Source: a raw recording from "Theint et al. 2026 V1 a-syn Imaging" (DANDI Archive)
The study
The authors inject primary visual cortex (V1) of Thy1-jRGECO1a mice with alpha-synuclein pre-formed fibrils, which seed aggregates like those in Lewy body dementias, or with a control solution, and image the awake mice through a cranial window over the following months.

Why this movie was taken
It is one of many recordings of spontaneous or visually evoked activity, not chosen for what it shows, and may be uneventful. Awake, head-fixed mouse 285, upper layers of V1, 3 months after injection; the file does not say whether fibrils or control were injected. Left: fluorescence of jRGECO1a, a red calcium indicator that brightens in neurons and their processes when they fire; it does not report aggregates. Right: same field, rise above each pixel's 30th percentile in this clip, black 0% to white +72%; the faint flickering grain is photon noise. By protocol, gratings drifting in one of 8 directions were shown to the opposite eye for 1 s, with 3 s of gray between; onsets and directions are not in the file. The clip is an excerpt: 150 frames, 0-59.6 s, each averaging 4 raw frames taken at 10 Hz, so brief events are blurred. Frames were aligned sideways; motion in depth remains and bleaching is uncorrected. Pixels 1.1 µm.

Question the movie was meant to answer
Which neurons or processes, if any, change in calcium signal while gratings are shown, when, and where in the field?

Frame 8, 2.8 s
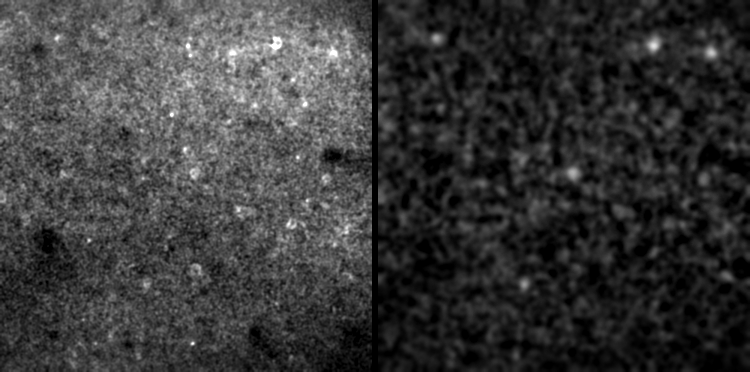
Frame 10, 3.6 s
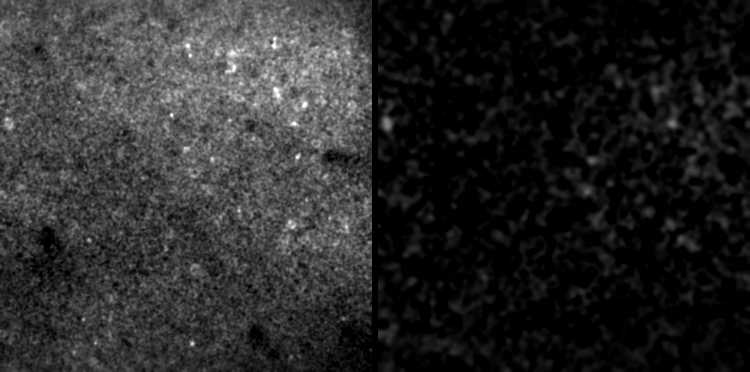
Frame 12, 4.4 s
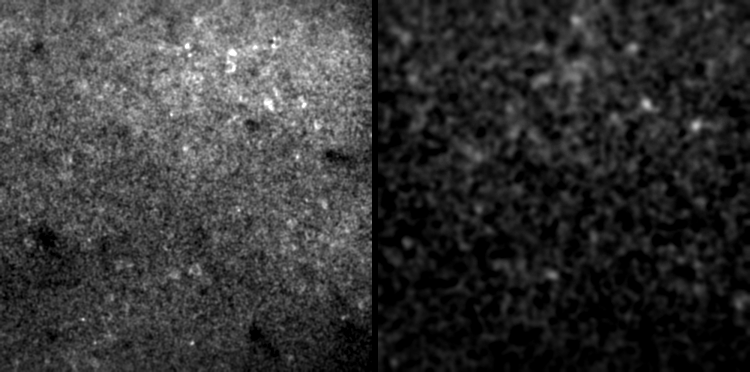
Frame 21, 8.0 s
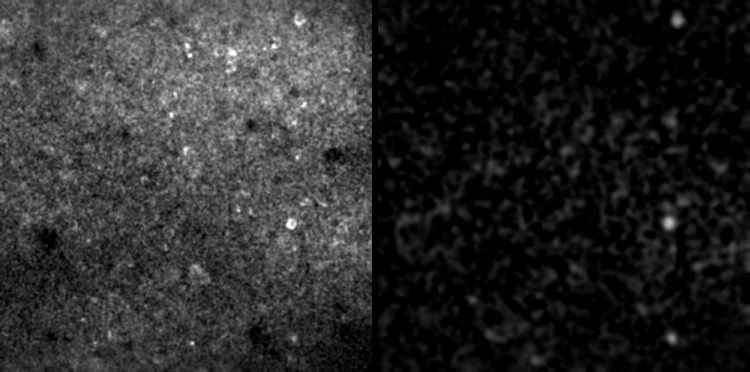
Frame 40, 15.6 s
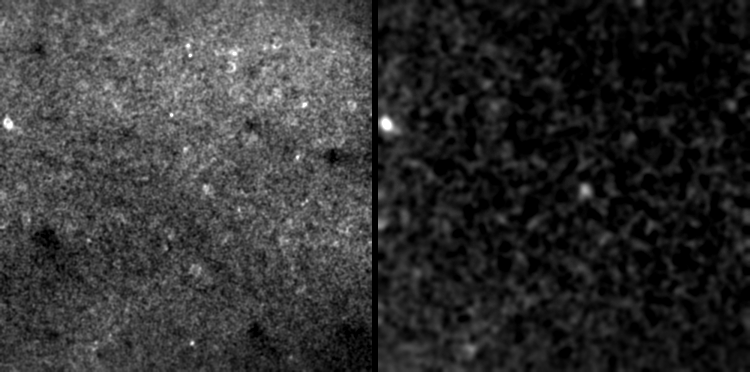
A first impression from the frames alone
Several cells repeat every 16 s, each in its own stimulus slot, as orientation-tuned neurons would. Seen: the soma beside the lower ring, which the summary lists only for 23.2-24.0 and 55.2-56.4 s, also has a weaker spot in the same place at 6.8 and 38.8 s, so its events lie about 16 s apart. The left-edge soma fires at 15.2, 31.2 and 47.2 s, and the left-vessel soma with its partner at 11.2, 27.2 and 43.2 s. These are three different slots of the 4 s cycle, each repeating after four cycles. The lower-right soma, by contrast, returns only after 32 s. Known: V1 neurons are often tuned to orientation, some with a direction preference, and mouse V1 mixes preferences locally. Inference: if directions advance in equal steps, 16 s separates opposite directions, so this small field would hold bidirectional cells for several orientations beside a direction-selective one. The lower-ring neighbour looks weaker in one half of the sequence, which suggests a direction bias. Caveats: it also has a weak spot at 2.8 s, and the left-edge soma also fires at 3.2 and 35.2 s, so tuning is not narrow.

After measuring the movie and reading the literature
Visual neurons repeat with an eight-step grating sequence
In one recording from a mouse's visual cortex, 13 of 74 active spots preferred the same step of a repeating 32-second cycle both times and 6 of 74 were active at every 16-second step, which fits ordinary neurons tuned to the direction or orientation of drifting stripes, although the stimulus order is not on file.

What cannot be tested comes first: no stimulus log is in the file, so orientation and direction are inferred from timing alone, in one 60-s clip that holds fewer than two full 32-s cycles.

The first reader saw several cells in mouse visual cortex light up again every 16 s, each in its own slot of the 4-s cycle. This is in the pixels. With local neuropil subtracted, the soma beside the lower ring fires at 6.8, 24.0, 38.8 and 56.0 s (and 2.8 s), the left-edge soma at 15.2, 31.2 and 47.6 s (and 3.2 and 35.6 s), and the left-vessel soma with its partner near 11.2, 27.2 and 43.2 s. The lower-right soma fires at 7.2 and 39.6 s only (frames). The left-vessel pair misses its next slot, at 59.2 s, so only 2 of the 4 named cells fill every slot.

The population supports a repeating sequence. Of 74 active regions, 13 prefer the same slot in both 32-s cycles (4.1 by chance) and 6 are active at every fourth trial (0.75 by chance, p 0.002). Recurrence is strongest at 32 s (p 0.0002), then 16 s (p 0.012); no other lag is raised. Without the five named cells 32 s stands and 16 s becomes borderline (p 0.03 or 0.056). Regions away from cells show neither.

Eight directions at 4 s each take 32 s, so a fixed order is the natural reading. That 16 s separates opposite directions is less sure: the opposite slot is second-best in only 3 of 13 reliable cells, or 6 of 11 one frame later, and the mean opposite response is not significant (p 0.22). A scrambled fixed order remains possible.

Other movies agree only in part. A significant 16-s repeat appears in 0 of 4 other grating movies. A phase-specific 32-s repeat appears in 1 of 4 (mouse 305, though not in the window predicted beforehand); a second has a 32-s rise on slow drift. The one spontaneous movie, from another mouse, shows neither.

Processing is an unlikely source. Averaging four frames only blurs events, and fixed projection or alignment cannot give neighbouring cells different slots. The right panel was used only to choose active regions. Excerpting does matter: few repeats limit every per-cell claim.

The source paper could not be opened. The nearest opened paper shows tuned V1 responses to eight directions in this indicator line; local mixing of preferences is also published. Nothing biological is left as new, and nothing here bears on alpha-synuclein, because the treatment is not stated.

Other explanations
(1) Fixed but scrambled order, so that steps k and k+4 are not opposite and the 16-s cells are broadly tuned or prefer two unrelated steps. For: opposite slot second-best in only 3/13, aligned test p 0.22, 16 s borderline without the named cells. Against: 6/74 active on every fourth trial against 0.75 expected, and 16 s the only other raised lag. About 31%. (2) Chance recurrence of spontaneous events picked by eye. For: 60 s, two to four events a cell, left-vessel pair misses its fourth slot. Against: 32 s is significant without the picked cells (p 0.0002-0.001). About 4%. (3) Motion in depth, arousal or neuropil at the trial rhythm. For: whole-field brightness swings from 64 to 94 grey levels. Against: different cells use different slots, local neuropil and common trial mean are subtracted, random regions show nothing. About 2%. (4) Fibril-related periodic activity: no evidence, treatment unknown. About 1%.

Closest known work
Nearest: PMC6181368 (opened): Thy1-jRGECO1a mice, two-photon V1 layer 2/3, gratings in 8 directions, tuned responses of single cells and orientation indices. Same indicator and stimulus type; differs in anaesthesia, known stimulus times and averaged trials. Nothing biological is left as new. PMC5078743 (opened): salt-and-pepper mix of preferred orientations in mouse V1 with sequentially changed orientations, noting that a fixed sequence gave tuning like a random one; pools opposite directions. PMC3779894 and PMC7092962 (not opened; search result only): orientation and direction selectivity in mouse V1; about half of neurons respond to gratings.

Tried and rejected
16-s repeat in the other grating movies: 0 of 4. Cross-validated tuning curve: no significant opposite peak, no 45-degree shoulders. Second-best slot opposite: 3/13, rising to 6/11 with another window, so window-dependent. My statement that the left-vessel pair fires in every possible slot was wrong: it misses the one at 59.2 s. Direction bias of the lower-ring neighbour: trial means 4.3 and 2.9 against 4.5 and 5.7, two repeats each, not established. A common onset-phase rule across movies failed for mouse 305. Other raised lags that this reading does not predict: 4 s in mouse 285 at 6 months (p 0.0014), at 8 months (0.0006), in 758 (0.012) and in the spontaneous movie (0.0002), probably slow drift or state; 36 s in 285 at 6 months (0.011); 28 s in 285 at 8 months (0.018). Windows were chosen after seeing traces.

